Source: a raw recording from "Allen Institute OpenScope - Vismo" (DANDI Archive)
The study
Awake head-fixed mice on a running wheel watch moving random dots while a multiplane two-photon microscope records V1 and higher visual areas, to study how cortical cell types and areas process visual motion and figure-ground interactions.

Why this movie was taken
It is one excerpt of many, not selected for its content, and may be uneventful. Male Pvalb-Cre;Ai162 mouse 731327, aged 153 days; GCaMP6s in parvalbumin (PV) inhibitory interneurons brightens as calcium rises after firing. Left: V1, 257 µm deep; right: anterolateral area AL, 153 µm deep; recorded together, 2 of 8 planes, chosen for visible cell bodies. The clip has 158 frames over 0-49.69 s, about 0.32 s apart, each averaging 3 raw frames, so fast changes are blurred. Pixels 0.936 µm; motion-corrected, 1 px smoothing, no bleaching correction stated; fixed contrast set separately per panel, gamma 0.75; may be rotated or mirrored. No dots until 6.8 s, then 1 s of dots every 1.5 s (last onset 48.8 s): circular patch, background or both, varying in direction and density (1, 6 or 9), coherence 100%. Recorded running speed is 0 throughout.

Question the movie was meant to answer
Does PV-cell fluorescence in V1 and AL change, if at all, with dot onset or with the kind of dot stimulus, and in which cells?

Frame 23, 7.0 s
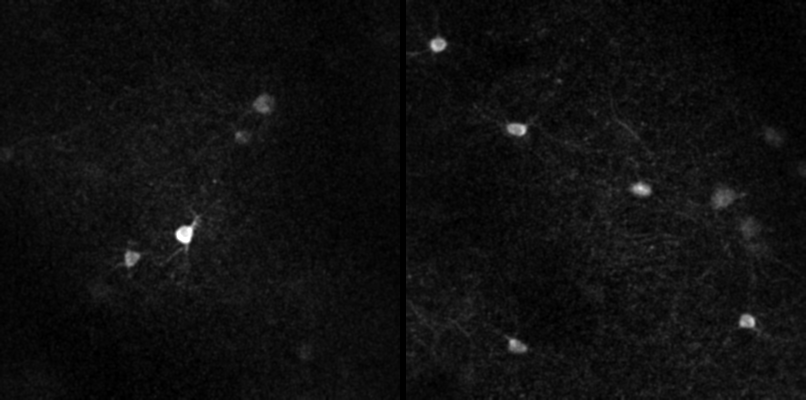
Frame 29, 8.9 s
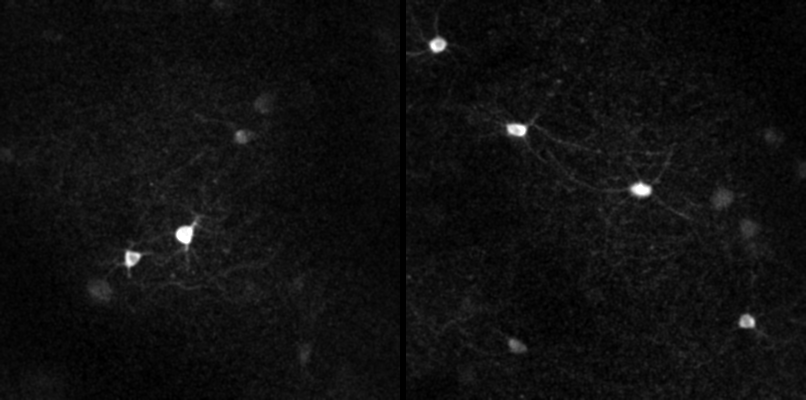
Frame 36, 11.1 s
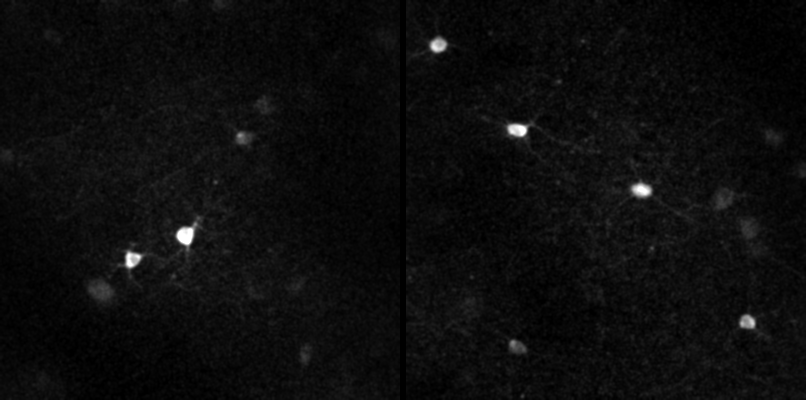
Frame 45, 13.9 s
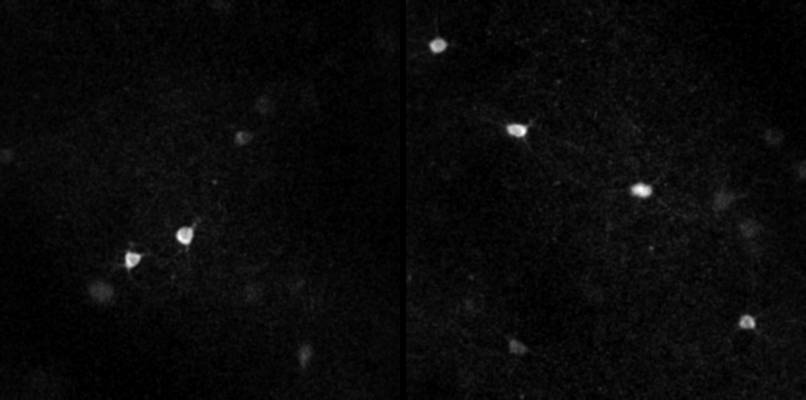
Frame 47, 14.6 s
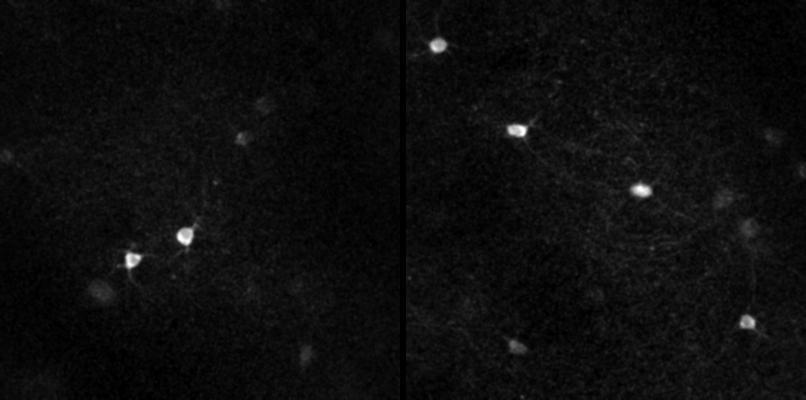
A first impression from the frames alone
Two adjacent V1 PV cells trade prominence slowly, over roughly 10-20 s. The frames show a slow alternation that the dot rhythm does not explain. The main cell dominates at 3-7 s. The angular cell stays bright from about 9 to 21 s, while the main cell weakens from about 13 s. At 25-29 s the main cell is bright and the angular cell dim; by 36.7-42 s the angular cell is bright and the main cell moderate; at 46.5-49.7 s the main cell dominates again. Nearby PV cells are often electrically coupled and share input (established), so they would be expected to co-vary. Alternation could mean different input pools, mutual inhibition between PV cells, or slow internal state (inference). The strongest alternative is axial drift: the soft soma beyond the angular cell strengthens and weakens roughly with it, and the main cell's nucleus becomes more visible when it is dim.

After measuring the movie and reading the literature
Neighbouring inhibitory cells vary independently, not in alternation
Two neighbouring inhibitory neurons in a mouse's visual cortex look as if they take turns being bright, but their signals are simply unrelated in this clip and rise together in two of three other recordings; part of the mismatch may follow which dots are on the screen.

Two tests come first. The one that would settle depth (registration to a z-stack, or a calcium-insensitive label) cannot be run. And the stimulus explanation, significant in this clip when trial labels are permuted (p 0.010), is not significant when the trial order is circularly shifted (p 0.10).

What is seen is a changing balance between two neighbouring PV cells in V1. The main-to-angular ratio is 3.1 before the dots, 1.1 at 13-21 s, 1.95 at 25-29.5 s, 1.05 at 37-42 s and 2.5 at the end. Turn-taking requires one to fall as the other rises, and that is absent: r is 0.29 over the clip and 0.04 after the first dots, or -0.03 in never-saturated pixels. The cells jump together at the first dots, and most of the ratio change is the angular cell's 3.5-fold swing. Only a strong anticorrelation, beyond about -0.57, is excluded. In three other sessions the same pair gives 0.83, -0.11 and 0.68. Significant anticorrelation occurs in 0 of 4 clips, so mutual inhibition is not supported.

Why do they diverge? The trial order contains a patch-only run at 24.8-28 s, when the main cell is bright and the angular cell dim, and six background-only trials from 36.8 s, when the main cell is weak. The difference between the cells follows patch minus background here (0.53), with the same sign in 3 of 3 other sessions (combined p about 0.002; individually significant in 2 of 3). Against this: only 1 of 3 is significant in unsaturated pixels or with the circular-shift null, the main cell's patch preference does not repeat, dropping either long run here leaves p 0.087 or 0.057, and the contrast is no stronger for this pair than for the main cell against two AL cells. I put about 50% on stimulus kind being a substantial part.

Drift remains possible. A one-pixel displacement explains 49% of the angular cell here, although aligned soma shapes are constant (0.994) and displacement explains only 10-16% of it elsewhere. State is possible too: this cell co-varies with PV cells in AL (0.83, 0.76), and pupil was not available.

The processing matters. A 50 s excerpt holds few slow cycles and lets random trial runs look like a rhythm; fixed display contrast clips the main cell's peaks; three-frame averaging cannot create a 10-20 s swing. Receptive fields and mechanism are untested. Heterogeneous centre-surround preference among V1 PV cells is already published (PMC5289925), so what remains new is small and specific to one pair in one mouse.

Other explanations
1. Drift. FOR: a real displacement of about 1 px, shared by V1 and AL (y r 0.87), follows A (r -0.69) and explains 49% of A but 4% of M; image-texture similarity falls with the change in A (-0.76; A's own dendrites may contribute). AGAINST: aligned soma patterns of M and A stay at 0.994 or more; removing displacement uncovers no anticorrelation (0.44; 0.10 post-onset); the stimulus effect survives (0.56, p 0.007); displacement explains 10-16% of A in the 3 other sessions. The decisive test, registration to a z-stack or a red label, cannot be run. About 15% as main cause; it may inflate A's swing.
2. Slow internal state. FOR: A co-varies with AL cells; in the movie with running M and A rise together (0.83). AGAINST: running is 0 here. Pupil not available, so untested. About 25% as main cause.
3. Mutual PV-PV inhibition. Predicts negative correlation; 0 of 4 clips show a significant one. Below 5%; a weak effect cannot be excluded, and it was not tested causally.
4. Chance trial order meeting slow signals. The circular-shift p of 0.10 keeps this open for this clip. About 25%.
5. Display saturation. Compresses M's peaks but unsaturated pixels agree; it weakens the stimulus result in the other sessions.

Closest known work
PMC5289925 (opened in part), the nearest: V1 PV cells have heterogeneous, bimodal size preference and surround suppression, followed across sessions. Same: PV cells in one area weigh centre and surround differently. Differs: gratings of varying size, not dot patch versus background. Left as new: only the dot patch/background contrast in one neighbouring pair, which is weak.
PMC6557841 (opened in part): spontaneous PV activity in layer 2/3 V1 is strongly synchronised (mean r 0.56). Same as the positive r in 2 sessions; differs from the near-zero r in this clip and one other.
PMC6290763 (opened in part): awake mouse V1 responds more to figures than background; electrophysiology, orientation-defined, not PV-specific.
PMC5030095 (not opened; abstract): locomotion raises PV activity.
PMC7366664 (not opened; abstract): coherent dot motion in V1 and higher areas, not PV-specific.

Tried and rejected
Slow anticorrelation: absent raw, smoothed, in unsaturated pixels, after displacement regression and after removing a common signal (partial r 0.16). Dot density as driver: p 0.93 for M, 0.19 for A. M's patch preference as a stand-alone result: 0 of 3 other sessions. Pair-specific opposite tuning: not specific. Not pursued: V1 soma F and AL soma a4 are bright before the dots and fade together at onset (r 0.94), weaker elsewhere (0.54, 0.36, 0.14).

